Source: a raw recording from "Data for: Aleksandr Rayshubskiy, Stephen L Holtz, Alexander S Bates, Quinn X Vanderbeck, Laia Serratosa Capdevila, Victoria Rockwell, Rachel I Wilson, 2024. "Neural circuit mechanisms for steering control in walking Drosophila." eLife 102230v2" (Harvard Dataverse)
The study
The paper concerns neural circuits for steering in walking Drosophila. This deposit holds 177 two-photon trials of the central complex from four experimental and four control flies. Labels suggest pump puffs (presumably ATP) were meant to activate P-EN1 neurons through the ATP-gated channel P2X2 while E-PG compass neurons were imaged; controls seem to lack the P-EN1 driver. All of this is inferred.

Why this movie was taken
It is one trial of that set, not chosen for what it shows. The fly is alive, inferred to be tethered on a ball; walking is not shown. Top: green is channel 1 (inferred GCaMP6f in E-PG neurons, a calcium indicator), magenta the red detector (source unknown). Bottom: green dF/F of the same field, black-red-yellow-white for 0 to 2.7, relative to each pixel's 20th percentile. Neuropil not named (possibly the ellipsoid body seen obliquely). 250 frames, 0.2420 s each, 0 to 60.5 s. Inferred puffs at 5.5, 14.1, 22.5, 32.8, 40.7 and 56.0 s; substance, dose and site not recorded. Each frame averages 3 volumes of 16 planes, so depths overlap. Smoothed, no motion correction, so brain movement can change dF/F. Scale and orientation unknown.

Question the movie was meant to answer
How is the green signal distributed across the field over time, and does it change in level or position around the puff times?

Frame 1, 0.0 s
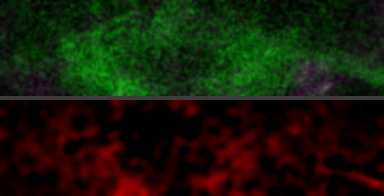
E-PG neurons, the fly's compass cells, are probably what glows here. In other work, each sends dendrites to one wedge of the ellipsoid body and an axon to the protocerebral bridge, and ring inhibition confines their activity to one calcium "bump" that tracks heading. P-EN1 neurons receive E-PG input in the bridge and project back to the ellipsoid body with an offset, so when a turn excites one side more than the other, the bump is pushed around the ring [PMC5440168]. Fly taste neurons ignore ATP unless P2X2 is driven in them [PMC7237442]; if central neurons behave alike, a puff onto P2X2-expressing P-EN1 cells should drive them directly and test whether the bump jumps. Whether this fly carries that driver is inferred.

At the start, the compass looks only weakly active. GCaMP fluorescence fills two broad lobes joined by a fainter arch around a dim centre, consistent with a ring seen obliquely, though raw brightness also reflects indicator and neurite density. The dF/F is low and patchy, slightly raised at the base of one lobe, in parts of the other and along a thin process beside it, so no single dominant bump stands out. The calcium may be genuinely spread out, or depth averaging may have blurred a weak bump. The red-detector patch beside one lobe has no known source.

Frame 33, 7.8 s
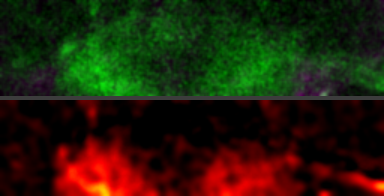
The compass network now forms a distinct bump, which crosses the ring just after the first puff and then comes back. E-PG calcium rises faintly in the lobe farther from the red-detector patch, then concentrates strongly in the arch at 2.7 s, fades there by 3.9 s, and is back in the far lobe at 5.1 s. These shifts precede the 5.5 s puff, so ongoing activity, probably turning by the fly, already moves the bump.

About 0.6 s after the puff, the bump slides from the far lobe's base into the rim below the centre (6.1 to 6.3 s), and by 6.8 s it sits very strongly at the base of the near lobe while the far lobe is nearly silent. Because the rim fills in between, this looks like rotation rather than a jump, with part of the rim cut off by the field edge. P-EN1 drive could have pushed the bump across, but one puff amid spontaneous movement cannot show that.

The hold is brief. At 7.3 s weak activity spans both lobes and the rim, by 7.5 s the far lobe's base dominates, and by 7.8 s both lobes are active, the far one more strongly, so the bump has swung back and may be crossing again. Raw GCaMP brightness changes lobes with it, so brain movement alone cannot explain these swings.

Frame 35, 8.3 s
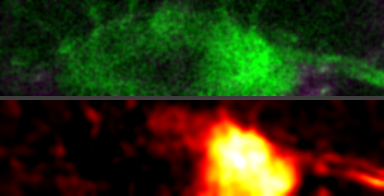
The E-PG bump crosses the ring a second time and stands as a single, strong peak in the near lobe. By 8.0 s, E-PG calcium in the far lobe has dropped almost to baseline while the base of the near lobe surges. By 8.3 s the activity has climbed through that lobe and the adjoining arch is starting to rise. This base-to-arch order favours one bump rotating from the far lobe through the rim, the route already visible just after the puff, although a jump within this single frame step remains possible. The double peak at 7.8 s was then probably the handover, with fading and rising GCaMP signals merged in one averaged frame.

Ring inhibition, known from other work, would explain why the far lobe falls silent as the near one wins. The stronger bump may reflect fast turning, which can raise its amplitude in other studies [PMC5440168]. No puff falls here; the last was about 2.5 s earlier, so lingering P-EN1 drive is possible but self-generated movement would suffice. The tissue sits lower at 8.0 s, hiding part of the rim, but raw GCaMP brightness also changes lobes, so the relocation is real.

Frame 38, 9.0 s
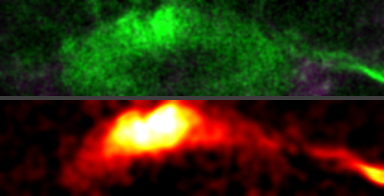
The E-PG bump keeps travelling in the same direction, out of the near lobe and into the arch. At 8.5 s calcium is falling in the near lobe while the adjoining arch rises, with active tissue bridging them. By 8.7 s the peak is in the arch, and by 9.0 s it is compact and strong on the arch's far-lobe side, with the near lobe almost at baseline. Passage through neighbouring tissue strengthens the case for a rotating bump, probably following a turn, with P-EN neurons shifting excitation to adjacent wedges as known from other work.

The peak dips in transit and then recovers. Moving activity averaged within each frame, plus indicator lag, could cause this, as could a real weakening during handover. The faint tail toward the near lobe fits slow GCaMP decay. The thin process brightens even as that lobe quiets, so it probably belongs to neurons not serving that lobe. With the last puff 3.5 s earlier, self-generated turning remains the simpler explanation.

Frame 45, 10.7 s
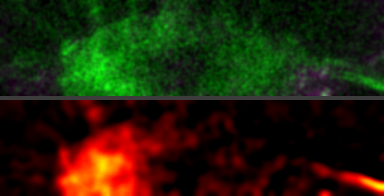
The E-PG bump pauses in the arch, then moves into the far lobe, still travelling in the same direction. Calcium peaks in the arch at 9.2 s, with the near lobe silent, and is still strong there at 9.5 s as the far lobe begins to rise. By 9.7 s activity spans both, and by 10.7 s it fills the far lobe while the arch is nearly quiet. Having left this lobe around 8 s, the bump has probably completed a circuit in about 3 s, as expected if the fly turned full circle, although the hidden stretch was inferred.

The weaker, broader bump may reflect slower turning, or a higher baseline in this lobe. Some of the abrupt drop is probably brain movement: at 10.2 s the tissue shifts, revealing neuropil closing the ring beneath the centre and thin false dF/F rims. The thin process flickers too, so its earlier brightening is weak evidence of neural activity. No puff falls here.

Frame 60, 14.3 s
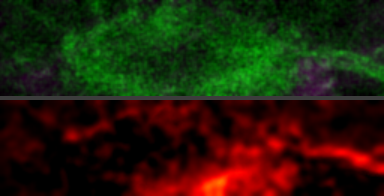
The E-PG bump lingers in the far lobe, backs up briefly, then swings across the ring. By 11.9 s, calcium stretches from that lobe into the arch, reversing the earlier direction. It recedes toward the lobe by 12.6 s and peaks strongly there at 13.1 s. Such back-and-forth fits small left and right turns, though walking is not shown.

By 13.6 s the far lobe is almost silent, and a compact bump sits on the lower rim at the base of the near lobe. This continues the earlier circuit and supports a route through the rim below the centre, although a jump remains possible. The swing precedes the 14.1 s puff, so the puff cannot have caused it.

Just after the puff, the bump is weaker and still near that base, too soon to judge any P-EN1 effect. The tissue also shifts, exposing more lower rim, so this movement probably distorts the bump's apparent strength and exact position.

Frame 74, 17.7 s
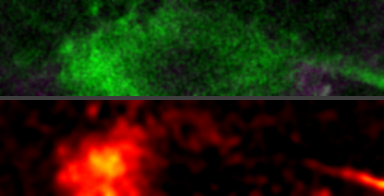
The E-PG bump holds at the base of the near lobe for more than a second after the puff, then makes another rapid sweep in its usual direction. Calcium there surges by 14.8 s and remains strong at 15.6 s. Because the bump was already at this site before the puff, the puff did not bring it there, but P-EN1 drive might have strengthened or held it. The rise is probably real: raw GCaMP brightness there peaks at 15.1 s, when the tissue sits lower and would hide rather than expose the rim. This is also where the bump sat about a second after the first puff.

By 16.0 s the bump fills the near lobe, by 16.5 s it stretches into the arch, and by 17.3 s it reaches the far lobe, where it is compact at 17.7 s with the near lobe almost silent. The elongated, then weaker signal in transit fits fast movement averaged within frames plus slow GCaMP decay. This repeats the earlier lap made without a fresh puff, so a self-generated turn would suffice, although delayed P-EN1 drive remains possible.

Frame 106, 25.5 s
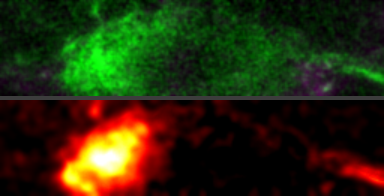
The E-PG bump stops making its usual laps and swings between the far lobe and the lower rim, once without a puff and once right after one. Far-lobe calcium weakens by 19.0 s, and weak activity lies along the rim at 19.3 s and spans both lobes until 20.4 s while the arch stays quiet. The bump then rebuilds in the far lobe and holds there, steady and strengthening, from 21.3 to 22.4 s.

The third puff at 22.5 s ends that hold. By 22.8 s, within about one frame of it, the far lobe has dimmed and activity fills the rim below the centre; by 23.3 s the bump sits on the rim and near-lobe base. The tissue is almost still during this crossing and raw GCaMP brightness follows it, so the shift is real and takes the visible rim route. It lasts about a second: both bases are active at 23.6 s, the far lobe's base leads at 23.8 s, and by 24.3 s that lobe holds one of the strongest bumps so far. By 25.5 s it has spread toward the arch, opposite to the earlier laps.

After all three puffs the bump has lain at the rim or near-lobe base about a second later. That fits P-EN1 drive pulling it to one site, with the return perhaps a corrective turn, but a startled turn or a chance crossing like that at 19.3 s remains possible.

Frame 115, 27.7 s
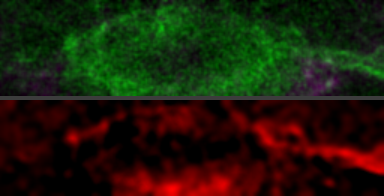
The E-PG bump holds in the far lobe for about another second, then leaves it abruptly. Its spread toward the arch at 25.5 s did not become a reverse lap: the bump extends toward the lobe's base at 25.8 s, weakens, and is strong again in the lobe at 26.7 s. By 27.0 s calcium there has collapsed, and weak activity appears along the rim below the centre, persisting at 27.7 s while the far lobe is nearly silent.

The bump has probably moved into the rim, its usual direction, and part of it may lie beyond the field. It could instead have weakened throughout the ring. The tissue moves little as the far lobe collapses, so that fall is largely real, but by 27.7 s it sits slightly higher, exposing more rim, so the later rim signal may be partly false. The last puff was over 4 s earlier, making a self-generated turn the simpler cause: the bump can leave this lobe for the rim without a fresh puff, though this rim signal is weaker than the one just after the third puff.

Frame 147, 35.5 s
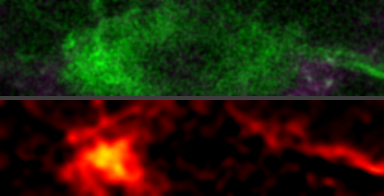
The E-PG bump completes the lap it had begun, then is briefly displaced from the far lobe after the fourth puff. By 28.9 s calcium has risen in the near lobe, so the rim signal at 27.7 s was probably a bump in transit rather than a network-wide collapse. It strengthens there at 29.9 s, stretches weakly through the arch at 30.4 s and is in the far lobe by 30.9 s, as expected for a self-generated turn. It dips to that lobe's base by 31.6 s, then strengthens in the lobe and by 32.8 s extends back toward the arch, probably a small opposite turn.

After the 32.8 s puff, the far lobe fades and calcium appears at the base of the near lobe by 33.3 s, peaking there and along the rim at 33.8 s with the far lobe weak. This begins while the tissue still sits low, so newly exposed rim does not explain it, and raw GCaMP brightness there more than doubles. From 34.3 to 34.7 s activity is weak and split between the far lobe and lower rim; by 35.0 s the far lobe leads again and by 35.5 s the bump is compact there.

This is the same site the bump occupied about a second after each earlier puff, which strengthens the case for P-EN1 drive. As after the third puff, the displacement lasts only about a second before the bump returns, perhaps as the fly turns back.

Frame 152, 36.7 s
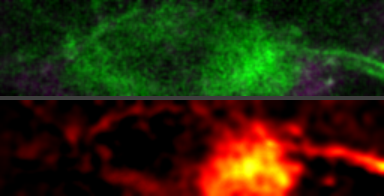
The E-PG bump leaves the far lobe and crosses the lower rim into the near lobe, its usual direction. Far-lobe calcium falls sharply by 35.7 s and shifts toward that lobe's base as the base of the near lobe begins to rise. At 36.0 s weaker activity runs along the rim between them, so this crossing too passes through neighbouring tissue, which favours rotation over a jump. The rim may be partly exaggerated by tissue movement.

Both lobes then stay weakly active until 36.4 s, when the near lobe is gaining and the far one fading. By 36.7 s the near lobe holds a broad, strong bump and the far lobe is almost silent. The bump may have paused astride the rim, partly outside the field, before ring inhibition sharpened it again; slow GCaMP decay would prolong the overlap. The last puff was about 3 s before this departure, and the bump had already returned from the displacement that followed it, so a self-generated turn is the simpler explanation, though lingering P-EN1 drive cannot be excluded.

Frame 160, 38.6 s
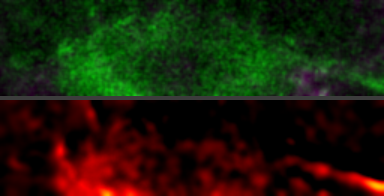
The E-PG bump appears to turn back, leaving the near lobe and re-forming in the far lobe by way of the lower rim rather than continuing into the arch. Near-lobe calcium is still strong at 36.9 s but has collapsed by 37.4 s, leaving weak activity near the base. That remnant persists at 37.7 s, then faint signal lies along the rim and far-lobe base at 37.9 s. The far lobe rebuilds through 38.6 s, strongest toward its base, while the arch stays nearly quiet.

A self-generated turn the opposite way is the likely cause, since the last puff was over 4 s before the collapse and the next has not come. The weak middle phase could be a real network-wide dip before recovery. However, the ring and the thin process also shift, pushing the lower rim out of the field, so a bump there would be partly hidden and the fall exaggerated. Raw GCaMP brightness switches lobes too, so the relocation itself is probably real.

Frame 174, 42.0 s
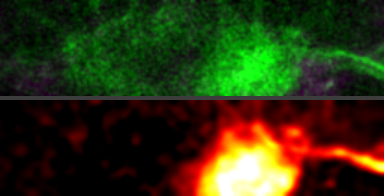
The E-PG bump continues its reverse course, then is abruptly displaced across the ring just after the fifth puff. Calcium builds through the far lobe by 39.8 s and advances toward the arch from 40.3 to 40.8 s, a gradual shift that probably reflects continued opposite turning.

At 41.1 s the far lobe and arch are fading, by 41.3 s a compact bump sits on the lower rim toward the near lobe, and by 41.5 s it is very strong there and at the near-lobe base, with the old site almost silent. By 42.0 s it has climbed into that lobe, among the strongest signals so far. Its tail along the rim and later climb fit the usual direction, though the crossing takes one frame and could be a jump. The tissue is nearly steady from 41.1 to 42.0 s and raw GCaMP brightness switches sides, so both the relocation and the rise are real.

This is the fifth puff in a row with the bump at the rim or near-lobe base about a second later, and here it comes against the direction the bump was moving. P-EN1 drive is therefore a good candidate, with ring inhibition silencing the old site. A rapid turn triggered by the puff itself would look similar.

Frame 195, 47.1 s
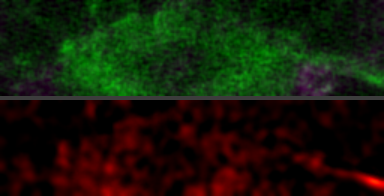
The E-PG bump continues in its usual direction from the near lobe toward the arch, then loses strength until no single heading stands out. Calcium is still very strong high in the near lobe at 42.8 s and stretches weaker into the arch at 43.7 s. By 44.7 s, only faint, patchy activity spans the arch and part of the far lobe.

A weak, broad bump is back in the near lobe at 45.4 s and lies toward its base at 46.2 s, suggesting a backward drift or re-formation. By 47.1 s the ring is diffusely weak, much as at the start.

The fly may have slowed or stopped, since bump amplitude falls with less movement in other studies. Fading P-EN1 drive could also contribute, but the last puff was over 6 s earlier. Either way, the displacement after that puff did not last. The ring and thin process sit lower by 46.2 s, so a bump on the lower rim could be partly outside the field.

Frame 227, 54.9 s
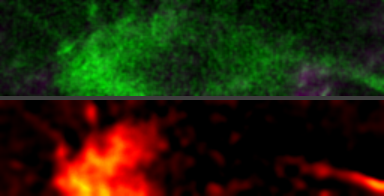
The compass recovers from its diffuse state and resumes moving, crossing the ring rapidly without a fresh puff. E-PG calcium re-forms weakly in the arch at 48.4 s, strengthens on the arch's near-lobe side by 49.4 s and then moves over its crown by 49.8 s, so the network had not lost its ability to hold one bump. The bump spans the arch and far lobe at 51.0 s, then switches within about half a second to the near lobe and its base, where it is strong at 51.5 to 52.0 s.

It then wavers. Weak activity lies along the rim from 52.2 s and reaches the far lobe's base at 52.7 s, a probable backward drift, before the near lobe regains it at 53.0 s. At 53.7 s it stretches into the arch, but by 54.2 s the far lobe is rising from its base while the arch dims, and by 54.9 s that lobe is strong and the near lobe almost silent. So the last leg may have run back through the rim rather than over the arch; the path is not resolved, and the tissue sits low at 54.4 s, hiding part of the rim.

The rapid switch at 51.5 s came over 10 s after the last puff, so the bump can reach the near-lobe base unaided, probably on a self-generated turn. That weakens the case for any single puff, though it peaks below most of the post-puff bumps there.

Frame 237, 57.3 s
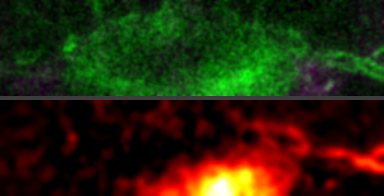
The E-PG bump reverses around the sixth puff and crosses the lower rim into the near lobe's base. Before the puff, calcium extends from the far lobe toward the arch and intensifies by 55.6 s, opposite to the usual laps. By 56.1 s it has pulled back into the far lobe; whether this began before the 56.0 s puff is unresolved. Activity spans the rim at 56.6 s while the far lobe fades, then peaks nearer the near lobe at 56.9 s and strongly at its base by 57.3 s.

This resembles the displacement after the fifth puff, but here the crossing is visible, favouring rotation over a jump. The tissue is nearly still throughout and raw GCaMP brightness also switches sides, so the relocation is real.

All six puffs have now been followed, about a second later, by a bump at the rim or near-lobe base, although before the second it was already there. In other work, local P-EN activation pulled the bump toward a predictable site. That strengthens the case for P-EN1 drive, but spontaneous crossings such as that at 51.5 s, and a turn startled by each puff, leave other causes possible.

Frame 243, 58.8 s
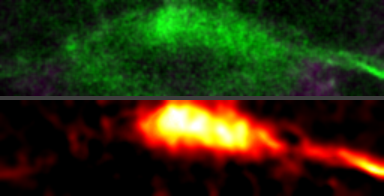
The E-PG bump does not stay where it settled after the sixth puff but rotates on through the near lobe into the arch, its usual direction. Calcium climbs from the lobe's base at 57.6 s, fills the lobe at 57.8 s, stretches weaker into the arch at 58.3 s and is strong there by 58.6 s, with the base almost silent. The peak then edges toward the far lobe at 58.8 s as the bump slows. Each step overlaps the last and raw GCaMP brightness follows it, so this is rotation rather than a jump.

The bump stays long even after slowing, so it is probably broad, with GCaMP decay extending its trailing side.

If P-EN1 drive pulled the bump to the near-lobe base, that hold was brief. What follows the hold varies: onward sweeps came after the second and fifth puffs and, after a swing back, the first, whereas after the third and fourth the bump turned back to the far lobe. An onward sweep also occurred around 29 to 31 s without a fresh puff, so continued turning by the fly would suffice.

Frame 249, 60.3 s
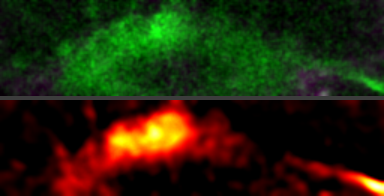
The E-PG bump pauses in the arch, weakens, then re-forms farther along its usual path, toward the far lobe. From 58.8 to 59.3 s, calcium falls but remains along the arch and its near-lobe side. By 59.8 s only weak activity spans the arch and far lobe; by 60.3 s a strong bump occupies the arch's far-lobe side, with a faint extension into that lobe and the near lobe almost silent.

The bump probably broadened or slackened before ring inhibition sharpened it again, perhaps as the fly slowed and resumed turning. The thin process also dims at 59.8 s and later sits lower, so brain movement probably exaggerates the dip. It recovers while the arch's near-lobe side does not, supporting a real shift.

The sixth puff was over 4 s earlier, and it left no lasting displacement. Any effect of the puffs is therefore a brief pull to one part of the ring, after which the compass resumes its own course.

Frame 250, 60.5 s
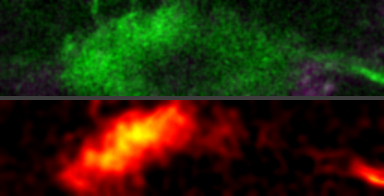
The E-PG bump moves on from the arch into the far lobe, its usual direction, as the recording ends. Within one frame, calcium falls on the arch's crown and rises through the upper far lobe toward its base, leaving one long, slightly weaker band across both. Such stretching fits a moving bump averaged over the frame, with slow GCaMP decay holding up the trailing side, so the lower peak need not mean weaker firing. The near lobe stays almost silent, as ring inhibition would predict.

The thin process shifts upward while the bump advances down the far lobe, and raw GCaMP brightens there too, so tissue movement alone cannot explain the advance. The process's own dimming is probably largely due to that shift.

This extends the re-formation at 60.3 s into a continuing rotation, probably driven by a self-generated turn, since the last puff was 4.5 s earlier. Whether the bump would have completed the lap is not recorded.

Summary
E-PG neurons probably carry the fly's heading as one calcium bump around the ellipsoid body. In other work, P-EN neurons shift that bump during turns, while inhibition keeps the rest of the ring quiet [PMC5440168]. Here the compass starts diffuse (0 s), then forms a bump before the first puff. The bump makes full laps from near lobe to arch to far lobe and back through the lower rim, part of which leaves the field (7.8–10.7, 13–18 and 27–31 s). Between laps it often lingers in the far lobe (35.5 s) or reverses (37–41 s). About a second after every puff it sits at the lower rim or near-lobe base (6.8, 15.1, 23.3, 33.8, 41.5, 57.3 s). From there it returns to the far lobe within about a second after the first, third and fourth puffs, and otherwise sweeps on. Activity becomes diffuse at 47.1 s and recovers by 49.8 s. After the sixth puff the bump passes through the arch and is entering the far lobe at 60.5 s.

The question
E-PG calcium usually forms one bump that moves around the ring and changes in strength, and it does change around the puffs. Within 0.3–0.6 s of five puffs the bump leaves the far lobe or arch for the rim and near-lobe base, where raw GCaMP brightness rises two- to fourfold with too little tissue movement to explain it. Before the second puff it was already there (13.6 s), and then strengthened. Such clustering is unlikely by chance in this trial, and six of the seven strongest visits to that site follow within about 1.3 s of a puff. In another trial of this fly, all five puffs were followed by the same shift.

The cause is less certain. The timing and fixed site fit P-EN1 drive. However, the bump also crosses there unaided (13.6, 36, 51.5 s), so single events prove little. Of two trials from flies inferred to lack the driver, one showed no consistent shift and one a weaker shift toward a fixed sector, so a puff may also startle the fly into turning, or P2X2 may leak. Walking data and a confirmed driver are needed.

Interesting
1. The puffs set where the bump goes but not what follows: it returned to the far lobe after the first, third and fourth, and swept on after the others. The fly may turn back to correct a displaced heading, or continue a turn already under way. I am confident of the pattern here and unsure of the reason. Compare bump and ball rotation after each puff across trials.

2. The bump repeatedly dwells in the far lobe (about 21–22, 24–27, 31–33 and 38–40 s) and goes back there after displacement. The fly may be holding a preferred heading, or this lobe may have a stronger local input. I am moderately sure of the dwelling and unsure of the reason. Rotating a visual cue, or comparing dwell sites across trials and flies, would help.

3. The bump's clear full laps all run the same way, although it makes shorter reversals (25.5, 37–41 s). The fly may favour turning one way, or the P-EN network may be imbalanced. I am fairly confident of the bias here, but not of its cause.

4. The bump nearly dissolves at 47.1 s, then re-forms by 49.8 s. Network drive may fall when the fly stops. My confidence is low to moderate, since a bump could be hidden beyond the lower rim. Image the whole ring with motion correction while recording walking speed.

